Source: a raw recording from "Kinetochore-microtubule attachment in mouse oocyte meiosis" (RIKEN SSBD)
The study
The authors examine how kinetochore-microtubule attachment stability is regulated in space and time during meiosis I in mouse oocytes, looking at Aurora B/C kinases and the phosphatase PP2A.

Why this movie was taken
It is one of several recordings of oocytes expressing different PP2A regulatory subunits, apparently made to compare where the subunits localise; other files show B56. Here the subunit is PR72 fused to three mEGFPs ("B2alpha" in the file name, presumably B''alpha). No drug or other treatment is stated. Left panel: confocal fluorescence, a maximum projection of 17 planes 1.5 µm apart; green is the PR72 fusion, magenta is H2B-mCherry (chromosomes). Right panel: transmitted light, middle plane only. The field is 30 µm; 60 frames, about 15 min apart, 0 to 887 min. The meiotic stage at time 0 is not recorded. Projection removes depth, and events shorter than 15 min can be missed. Whole-field jumps are probably stage re-centring on the chromosomes. Images are smoothed, gamma 0.8, with one fixed contrast per channel for this movie alone, so a weak channel may show mostly background and brightness cannot be compared between movies; bleaching is uncorrected. The recording was not selected for its content and may be uneventful.

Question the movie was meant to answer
Where is the PR72 fusion relative to the chromosomes, and does this change over the recording?

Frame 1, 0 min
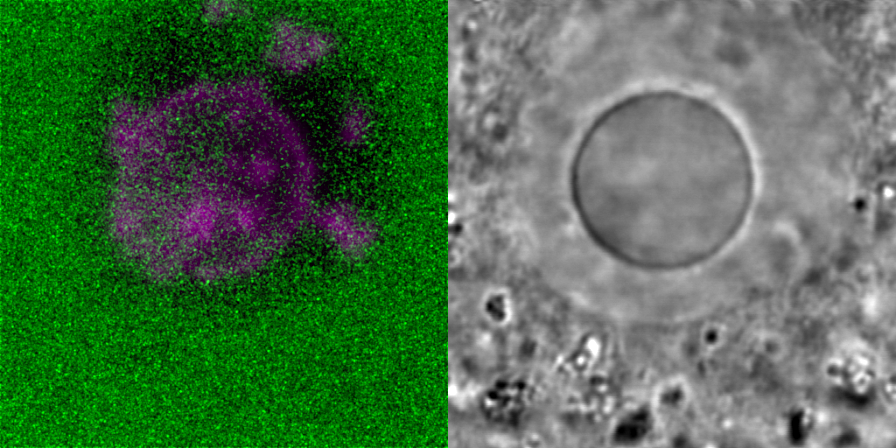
This is a fully grown mouse oocyte still arrested in prophase I, with its nucleus, the germinal vesicle, intact. In transmitted light the large smooth sphere, about 12 µm across, is the compact nucleolus; clear nucleoplasm surrounds it, and granular, organelle-rich cytoplasm begins outside. H2B-mCherry shows chromatin wrapped around the nucleolus as a rim with denser clumps, plus separate patches farther out in the nucleus. This resembles the "surrounded nucleolus" state, which in other work goes with transcriptional silence and readiness to mature.

When CDK1 activity rises, such oocytes normally dismantle the envelope, condense their bivalents and build a spindle without centrosomes. Over hours, Aurora B/C destabilises faulty kinetochore-microtubule attachments while PP2A opposes it, until homologues separate and a polar body forms. PP2A's regulatory subunits direct where the phosphatase acts, and B56 is known to bring it to kinetochores and centromeres. The movie asks whether PR72 goes to chromosomes too.

For now PR72 is mainly cytoplasmic, diffuse and grainy, and depleted from the germinal vesicle with no enrichment on chromatin. The intact envelope probably keeps this large fusion out; the sparse signal over the nucleus may be noise or cytoplasm projected from above and below. Access to chromosomes can be tested only after breakdown.

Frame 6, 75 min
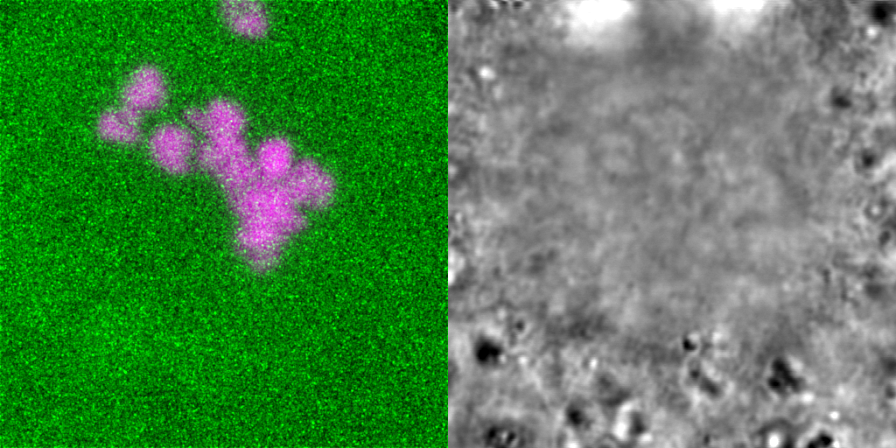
The oocyte has resumed meiosis: its germinal vesicle broke down between 30 and 45 min. Until 30 min the envelope and nucleolus stayed intact while H2B-labelled chromatin drew into denser clumps. By 45 min both were gone, and the chromatin had collapsed into one compact mass with a thin loop beside it. CDK1-driven phosphorylation of lamins, nuclear pores and condensins probably underlies this rapid switch. Organelles still largely stay out of the former nuclear region.

By 75 min the mass has opened into rounded bodies about 2–3 µm wide, probably condensed bivalents, some single and others still clustered. The loop has disappeared, perhaps by compaction into one of the outlying bodies. Microtubules growing around the chromatin may be separating the bivalents, but none are labelled.

PR72 floods the former nucleus at breakdown, supporting the envelope as its barrier. Now able to reach chromosomes, it remains diffuse, with no distinct kinetochore-like spots; overlap in this projection does not show binding.

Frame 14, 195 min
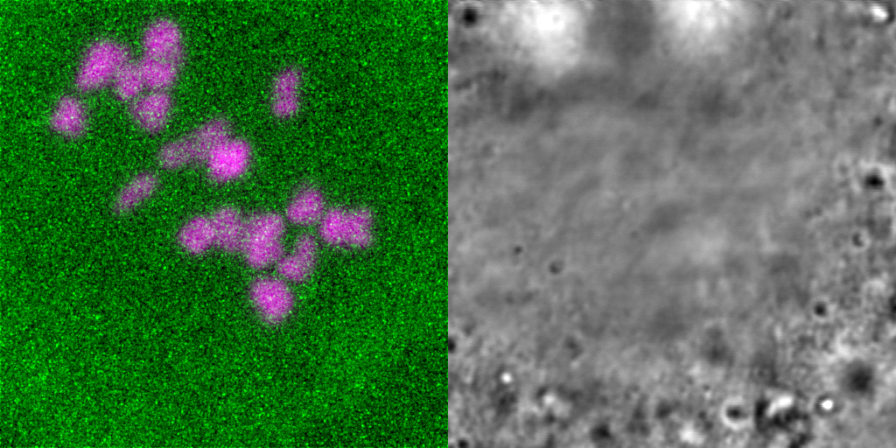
The oocyte is in early prometaphase I, separating its bivalents from one another but not yet aligning them. The largest H2B clump loosens from 90 to 135 min, and by 180–195 min most bodies stand alone or in small groups scattered over about 20 µm. Several now show two lobes or a short rod, as expected for condensed bivalents; overlap in the projection prevents a secure count. Condensation probably resolves them while growing microtubules and their motors push them apart. The organelle-poor zone looks smoother and faintly streaked by 195 min, which could reflect an assembling spindle, but no poles or chromosome belt are visible. In other mouse oocytes, attachments at this stage are still unstable, with Aurora B/C favoured over PP2A.

PR72 remains diffuse around the chromosomes, with no centromeric or kinetochore foci; specks over them resemble the background grain. It becomes somewhat dimmer around the bivalents than in the neighbouring organelle-rich cytoplasm, perhaps through bleaching plus partial exclusion, so nothing indicates recruitment.

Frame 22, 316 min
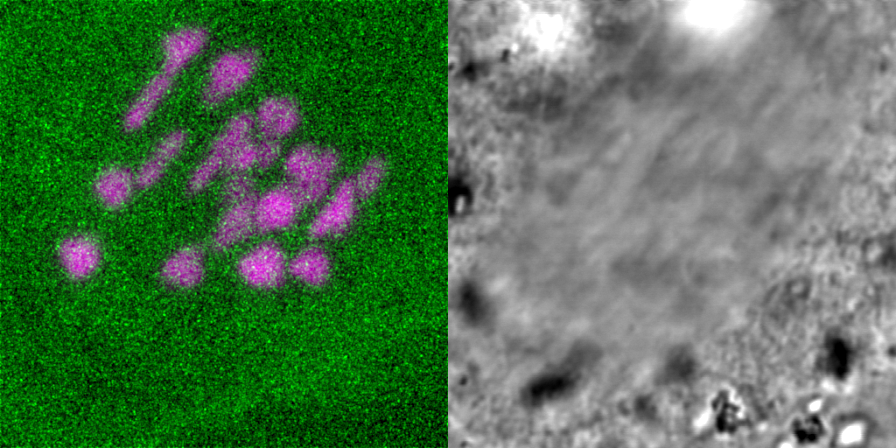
The oocyte now appears to have a spindle with a shared axis, and its bivalents are coming under pulling force along it. From 210 min a few rounded bodies become oblique rods. By 241–271 min several rods lie roughly parallel, and at 316 min many share one direction, with single ones about 4–5 µm long; the longest may be two end to end. Faint streaks in the organelle-poor zone run the same way, probably spindle fibres. Kinetochores of paired homologues are probably being drawn toward opposite poles while chiasmata and cohesin hold them together.

Alignment is incomplete. The bivalents roughly form a band across this axis around 256–271 min but are spread out again by 301–316 min, and several remain round, perhaps under less tension or tilted. In other mouse oocytes, repeated Aurora-dependent attachment correction occurs at this stage.

PR72 stays diffuse and somewhat dim around the chromosomes, without kinetochore foci, even as the bivalents stretch.

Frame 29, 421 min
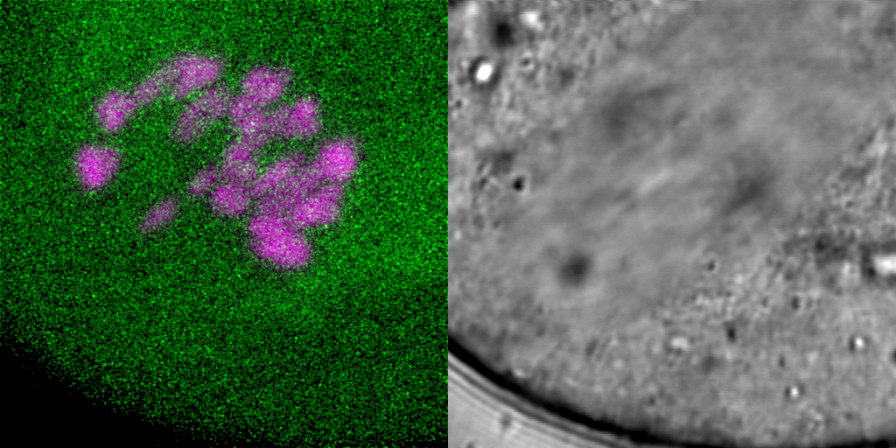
The oocyte remains in prometaphase I, and its spindle is probably starting to move toward the cortex. The nearest cell edge first appears at 391 min and comes closer to the chromosomes through 421 min. It lies roughly ahead of one end of the axis shared by the rods and streaks, fitting migration with one pole leading. In other mouse oocytes actin drives this movement, making the coming division asymmetric. Rolling or drift of the oocyte remains possible.

The bivalents are still rearranging about six hours after breakdown. Stretched rods persist, but the group goes from an open ring at 361 min to a loose band across the axis at 421 min, with a tighter cluster on one flank and stragglers elsewhere. Kinetochore attachments are probably still being corrected, though slow congression would look similar.

PR72 stays off centromeres and the cortex, and is brightest in organelle-rich cytoplasm beside the spindle. The black exterior shows this diffuse signal comes from the cell, although autofluorescence may contribute.

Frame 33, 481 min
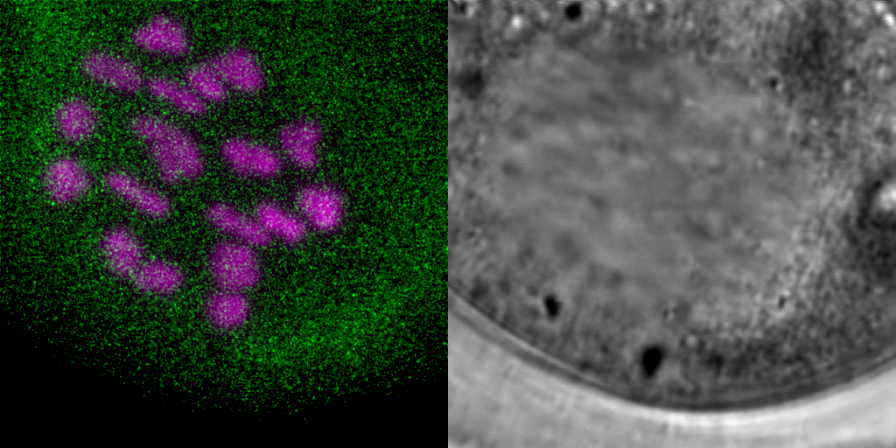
The oocyte is still in prometaphase I, and its chromosomes have lost the band they had formed. From 436 to 451 min the bivalents gather into an oblique band about 10 µm deep. By 466 min they spread, and at 481 min they lie apart over nearly 20 µm. I count roughly 18–20 bodies, close to the mouse's 20 bivalents, so homologues probably remain joined.

The rods' shared axis swings through about 60° between 451 and 481 min, so the spindle or the whole oocyte has rotated. Rotation could expose the band more face-on, but several rods still look 4–5 µm long, suggesting that alignment has also loosened. Unstable attachments or weakened spindle organisation could cause this. The axis now runs nearly parallel to the nearest cortex, so neither pole is leading toward it at this moment.

PR72 dims quickly, most around the bivalents, with peripheral cytoplasm brighter. Less cytoplasm within the imaged depth after rotation, with bleaching, probably explains this better than loss of protein. No kinetochore foci appear as the background falls.

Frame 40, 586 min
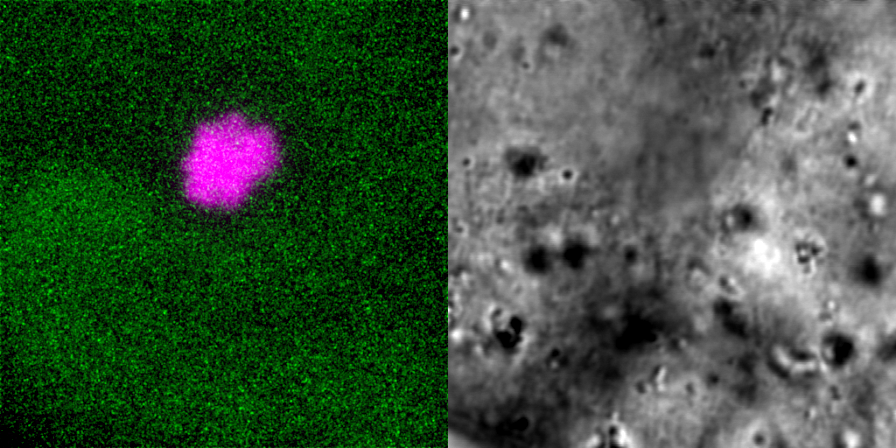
The oocyte has probably gone through anaphase I and begun extruding its first polar body, just over eight hours after breakdown. By 511 min many bivalents are stretched rods about 4–5 µm long, on an axis pointing roughly at the nearest cortex. At 526 min they still spread over about 20 µm without a tight plate; in other mouse oocytes misaligned bivalents need not block this division (PMC3898714).

At 541 min a bulge about 21 µm wide holds a loose chromosome group, with one straggler toward the main cytoplasm, and the visible H2B signal has fallen to about half. It stays near half in the sharp frames from 571 min, as expected if homologues parted between 526 and 541 min and one set left the field. The separation itself was not caught; a faint H2B haze beside the straggler may be the other set out of focus. The bulge need not be oversized: control first polar bodies reach about 40% of oocyte diameter (PMC7341875).

By 556 min the followed chromosomes form one mass about 9 µm long, which is about 8 µm by 586 min, resembling a set clustered after anaphase. Its H2B signal intensifies through sharper focus and compaction. The granular cytoplasm resembles that seen around the germinal vesicle, so it does not indicate degeneration; the view has probably moved to the set kept by the oocyte.

PR72 brightens again, perhaps because more cytoplasm lies within the imaged depth, yet shows no chromatin enrichment.

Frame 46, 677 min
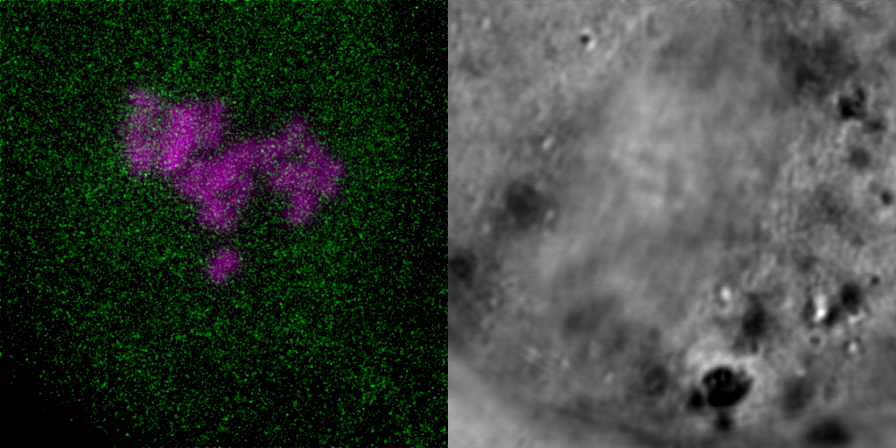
The chromosomes are reopening from their collapsed mass, as the oocyte enters prometaphase II without an intervening nucleus. The mass stays compact through 601 min, loosens at 616 min and sheds a group of chromosomes on one flank at 631 min. By 646 min it has become separate, partly clustered bodies spread over about 13 µm. The surrounding organelle-poor zone enlarges and shows oblique streaks, probably microtubules of a new spindle pushing and pulling the chromosomes apart. At 677 min they form an irregular group with one straggler, so no metaphase plate exists.

Even when the chromosomes are spread out, their total H2B signal remains only about half to two-thirds of that before the cell bulged. Compaction in the projection therefore cannot explain the loss, and this is probably the single set left after anaphase I rather than the whole complement returning to meiosis I. I cannot count 20 chromosomes, so equal segregation is unproven.

A diffuse PR72-richer area beside the chromosomes persists to about 662 min and then fades, possibly overlapping cytoplasm moving out of the imaged depth. PR72 then dims overall and forms no chromosomal foci above the grain.

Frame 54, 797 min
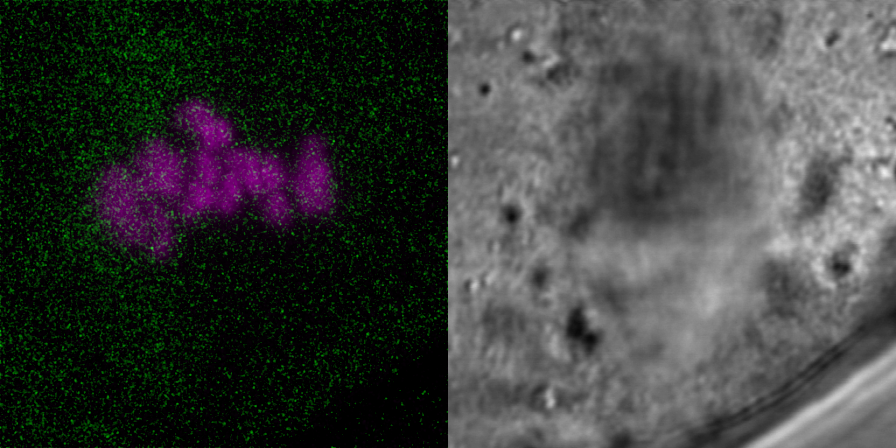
The chromosomes aligned into a metaphase-like plate of the second meiotic spindle and then partly lost it. The straggler rejoins the group by 692–722 min, and by 737 min all visible chromosomes form a band about 17–18 µm long and 6 µm deep. Faint fibres cross the organelle-poor zone roughly perpendicular to the band, as expected if kinetochores are being balanced between two poles. The plate tilts at 752 min. By 782–797 min it has thickened to about 9 µm, with one flank spreading and a chromosome or small cluster apart at the other. Tilting could contribute, but attachments have probably not all stabilised.

The plate shows that the second spindle works. Its H2B signal remains about half that of the first-division bivalents, supporting a single chromosome set. A rounded neighbour pressed against the cell at 707–722 min could be the first polar body, but no chromatin is visible in it.

PR72 stays diffuse and dim, stronger in the cytoplasm beside one flank than toward the nearest cortex, probably reflecting cytoplasm thickness. Neither alignment nor its loss brings kinetochore foci.

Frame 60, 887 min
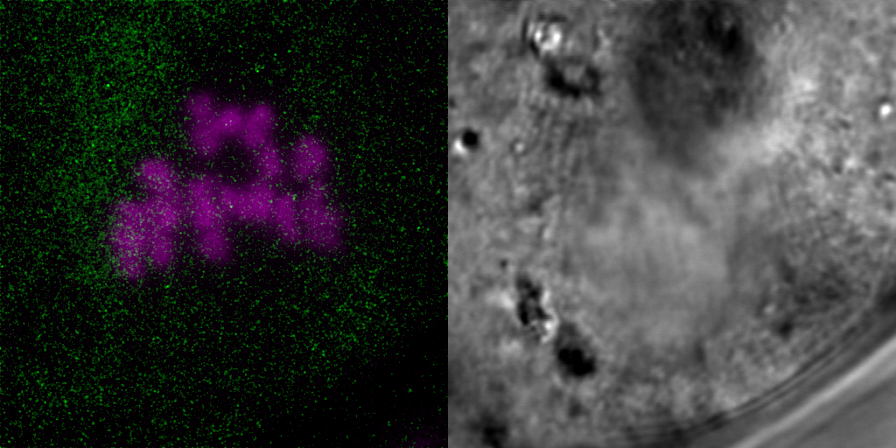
The oocyte ends the recording with a second meiotic spindle but no stable plate. Chromosomes retighten into a band about 7 µm deep at 812 min, then disperse along the spindle axis to about 11 µm by 842 min. They briefly look like two loose rows, but regroup partly by 857–872 min, so this is not anaphase. At 887 min some form an arc around a chromosome-free gap on the side away from the cortex, perhaps a ring seen obliquely. Parallel fibres still run from the chromosomes toward the cortex at 812 and 872 min, so repeated loss and correction of attachments, or weak spindle organisation, is likely. In other mouse oocytes Aurora B and C help maintain alignment at this division (PMC11442388).

The H2B signal is still little more than half that before the first division. A small H2B patch outside the cell, cut off at the edge at 887 min, is probably polar body chromatin, though too little is in view to be sure.

PR72 briefly brightens throughout the cytoplasm at 857 min, then falls back. It stays dim around the chromosomes and stronger in the flanking cytoplasm. Across the recording, PR72 loses its nuclear exclusion at breakdown but shows no detectable chromosomal or kinetochore enrichment; a weak kinetochore pool could be missed.

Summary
A mouse oocyte matures by dismantling its nucleus, condensing paired homologues into bivalents and letting spindle microtubules pull their kinetochores toward opposite poles, with Aurora B/C and PP2A setting attachment stability. This oocyte began in prophase I and broke down its germinal vesicle between 30 and 45 min. Its chromatin collapsed into one mass, then separated into scattered bivalents by 195 min. From about 241 min bivalents stretched along a shared axis, suggesting spindle tension, but a band formed at 436–451 min had dispersed by 481 min. Between 526 and 541 min the cell bulged, and the H2B signal in view fell to about half and stayed between about half and two-thirds, so anaphase I with polar body extrusion is the best reading, although the separating sets were not caught together. The followed set clustered into a compact mass, reopened from 616 min, formed a plate on a second spindle at 737 min, and partly lost it, without anaphase, by 887 min. Equal segregation remains unproven.

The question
The movie answers this partly. PR72 is cytoplasmic and depleted from the intact germinal vesicle at 0 min, then enters the former nuclear region at breakdown (by 45 min). This is its one clear change relative to chromosomes. Afterwards it stays diffuse, often dimmer around chromosomes than in flanking cytoplasm (195, 481, 887 min). No kinetochore, centromere or chromosome-arm enrichment appears during stretching, division, clustering, reopening or realignment. Three other PR72 oocytes likewise show no clear enrichment, whereas one B56 oocyte shows signal about 1.4–1.8 times higher over its late, mostly second-division chromosomes than beside them. That B56 signal was broad, without distinct foci, so missing foci are weaker evidence than missing overall enrichment. Specks over chromatin match background grain, and projection overlap is not binding. Later dimming could reflect bleaching or less cytoplasm within the imaged depth. With no kinetochore marker, a weak or brief PR72 pool cannot be excluded.

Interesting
1. The bivalents form a band by 451 min but disperse by 481 min, while their axis rotates, and they are still spread over about 20 µm at 526 min, just before division. Attachments or spindle organisation may be unstable, perhaps through excess PR72 competing with other PP2A subunits. I am moderately sure alignment loosened, but unsure of the cause. Compare uninjected and mEGFP-only oocytes, with labelled microtubules and cold-stable attachment assays.

2. The oocyte divides about eight hours after breakdown without a tight plate in view, yet two other PR72 oocytes show no division in a similar recording. The halved H2B signal here, absent in those two, makes division likely; whether checkpoint control or attachment stability sets the difference is unknown. Misaligned bivalents need not block this division in other mouse oocytes (PMC3898714). Whole-oocyte imaging with kinetochore counts and a securin or cyclin B1 reporter would test it.

3. PR72 stays dimmer around the chromosomes than in organelle-rich cytoplasm long after envelope breakdown, and other PR72 oocytes show the same dim zone, more strongly in two of them. It may associate with organelles or be excluded by the spindle, though cytoplasm thickness or autofluorescence could contribute. I am moderately sure of the pattern, not its cause; single planes, free mEGFP and organelle markers would test it.

